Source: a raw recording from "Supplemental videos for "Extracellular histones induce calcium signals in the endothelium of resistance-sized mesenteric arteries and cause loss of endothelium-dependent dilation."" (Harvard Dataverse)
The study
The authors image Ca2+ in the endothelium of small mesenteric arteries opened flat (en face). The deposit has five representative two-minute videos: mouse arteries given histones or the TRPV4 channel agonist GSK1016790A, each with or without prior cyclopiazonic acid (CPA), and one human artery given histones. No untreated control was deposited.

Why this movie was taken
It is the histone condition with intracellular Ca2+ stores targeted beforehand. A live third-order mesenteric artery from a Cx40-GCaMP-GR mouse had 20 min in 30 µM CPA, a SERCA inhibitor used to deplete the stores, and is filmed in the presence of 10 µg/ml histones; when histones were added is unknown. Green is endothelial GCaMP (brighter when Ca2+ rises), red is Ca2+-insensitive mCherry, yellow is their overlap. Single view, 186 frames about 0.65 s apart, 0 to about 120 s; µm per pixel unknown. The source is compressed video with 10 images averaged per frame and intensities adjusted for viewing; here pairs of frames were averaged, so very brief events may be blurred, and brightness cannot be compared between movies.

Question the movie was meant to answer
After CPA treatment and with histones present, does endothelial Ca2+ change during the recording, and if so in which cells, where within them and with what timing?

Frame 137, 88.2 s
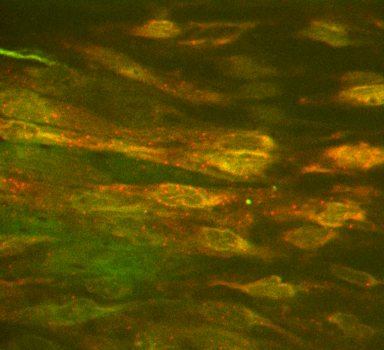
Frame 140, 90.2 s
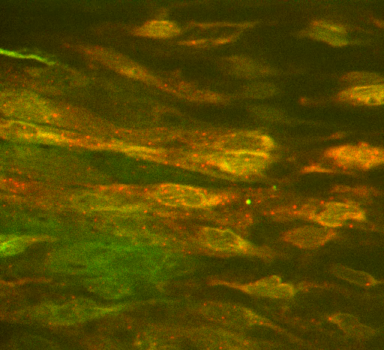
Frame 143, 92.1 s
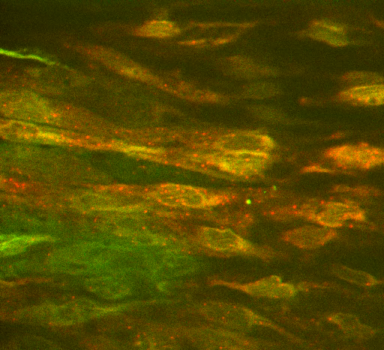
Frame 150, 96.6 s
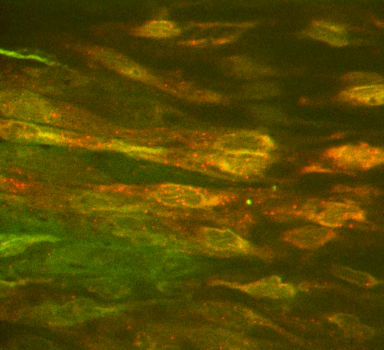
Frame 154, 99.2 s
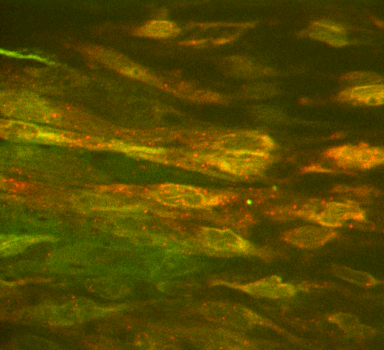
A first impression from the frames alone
Very slow Ca2+ rise that creeps along one cell after CPA. Frames: the inner taper brightens from about 82 s, peaks near 101 s and then fades. The left-edge end peaks about 10 s later, while most other cells stay steady. Inference: this is slower than the 2-3 s filling of other cells, so it may be weak sustained entry in a narrow process, buffered diffusion or stepwise recruitment, rather than a regenerative wave. It might also be two independent sources, or a second cell lying over the taper.

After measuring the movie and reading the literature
Slow, uneven calcium rise along one artery cell
In one artery-lining cell, calcium rose slowly in the cell's thin arm and the nucleus end peaked about ten seconds later; whether calcium seeped along the cell or a second site or neighbouring cells added to the late rise could not be settled.

One cell, one event. The decisive tests (removing outside Ca2+, local uncaging, proof that stores were empty) cannot be run on this movie, and a correction for a neighbouring cell went against the favoured reading.

What is seen. A lining cell has its nucleus at the left edge and a thin arm reaching towards the middle. From about 80-84 s the arm brightens in the Ca2+-sensitive colour while red does not rise. It peaks near 101 s at 56-70% above baseline; the nucleus end, at 18-24%, peaks at 111-112 s. Half-rise is earliest, 88 s, inside the arm and later in both directions. In 6 of 6 left segments it was later than in all 500 simulations of simultaneous brightening with real noise. The first reader's timing holds. The claim that most other cells were steady does not: the lower-left cells and central pair were active and the upper-left neighbour rose about 12%.

What is not settled. Local supply in the arm with seepage towards the nucleus is my best reading at about 40%. Diffusion beat a simultaneous copy in 11 of 12 uncorrected fits. But the fitted diffusivity drifts with the boundary, which a synthetic diffusing cell with the same noise did not. Left of x≈110 the cell half-rises almost together at 95-96 s, amplitudes stop falling, and peak time steps from about 106 to 111 s. Subtracting the neighbour's rise removes up to half of the left-end signal and reverses 9 of the 12 comparisons, although a 4-5 s peak lag between bridge and far end remains. A second source or a shared regional rise is nearly as likely, at about 38%.

Could the recording have made it? Averaging and the 0.65 s frame interval cannot create a ten-second lag; drift is below 0.35 px. Haze from cells at other depths could feed the left end, because projection is unknown. The movie stops at 120 s, so the left end's decline is not seen, and the authors chose the excerpt.

How unusual? It spread slowest of 9 trackable events here, but two others rose almost as slowly and CPA+GSK101 has slower rises. Clean repeats: 0 of 3 movies. One movie per condition cannot implicate CPA or histones.

The source paper was unreadable. The nearest opened paper, PMC6692577, already reports that CPA slows Ca2+ spread in mesenteric endothelium to 3.6 µm/s, near the roughly 3 µm/s here under an assumed pixel size. What is left as new is a lag profile along one cell.

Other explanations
1. Second source or regional recruitment adding to the left half (about 38%). For: neighbour rising from about 87-92 s, near-flat left half-rise, peak step near x≈80, non-falling amplitude, failure of diffusion after neighbour subtraction. Against: half-rise intermediate between source and left half at x 95-125, V shape, far peak still 4-5 s after the bridge after subtraction.
2. Slow store-assisted wave from incompletely emptied stores (about 12%). For: no store check; CPA slows but does not abolish waves in PMC6692577. Against: taper 0.56-0.70 against left end 0.18-0.24, 10 s rise.
3. Overlapping second cell or out-of-focus haze (about 8%). For: signal forks at its right end, neighbour rises, projection unknown. Against: one continuous tapering outline from nucleus to x≈165.
4. Movement, focus or video processing (about 2%). Against: sub-pixel drift; red does not rise with green.

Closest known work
PMC6692577 (passages opened) is the nearest: in en face mesenteric endothelium given a TRPV4 agonist, CPA slows propagation from 8.6±0.4 to 3.6±0.5 µm/s and lowers amplitude, and slow rises are separated from waves. Same: tissue type, CPA, slow spread, similar speed under our assumed scale. Differs: no histones, dye instead of GCaMP, population values. Left as new: only a lag profile along one cell.
PMC12338662 (passages opened; cites the source paper): irregular histone Ca2+ events in mouse mesenteric arteries; abstract reports block by Gd3+ and evidence against ORAI; membrane dye enters at hot spots and spreads. Differs: the spreading signal is dye, 50 µg/ml histones, no CPA found in passages read.
PMC4335178 (passages opened): free Ca2+ diffuses at about 220 µm²/s, buffers slow it. Neurons.
PMC7985063 (search text only): CPA activates Ca2+ signalling in vascular endothelial cells.

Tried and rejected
- One diffusion constant: rejected; drifts with boundary and normalisation, unlike the synthetic control. The fit favouring 200 in a check is discarded (unstable above about 385).
- Far end above bridge as proof of a second source: 1 of 3 normalisations above, 1 tie, 1 below.
- Level summed signal as proof of redistribution: only about 10 s, and balance of gain and loss is possible.
- Open left end: best residual 0.133 at D=600, no better.
- Unique to CPA+histones: CPA+GSK101 has rises up to 24.8 s; histone alone 10.2 and 9.6 s; GSK 19.5 and 12.4 s, both cut by the movie end.
- CPA+GSK101 as a clean repeat: two patches.
- Correction to my first draft: it called amplitude falling with distance, 'slowest of 15', and diffusion 55% likely; all are narrowed here.

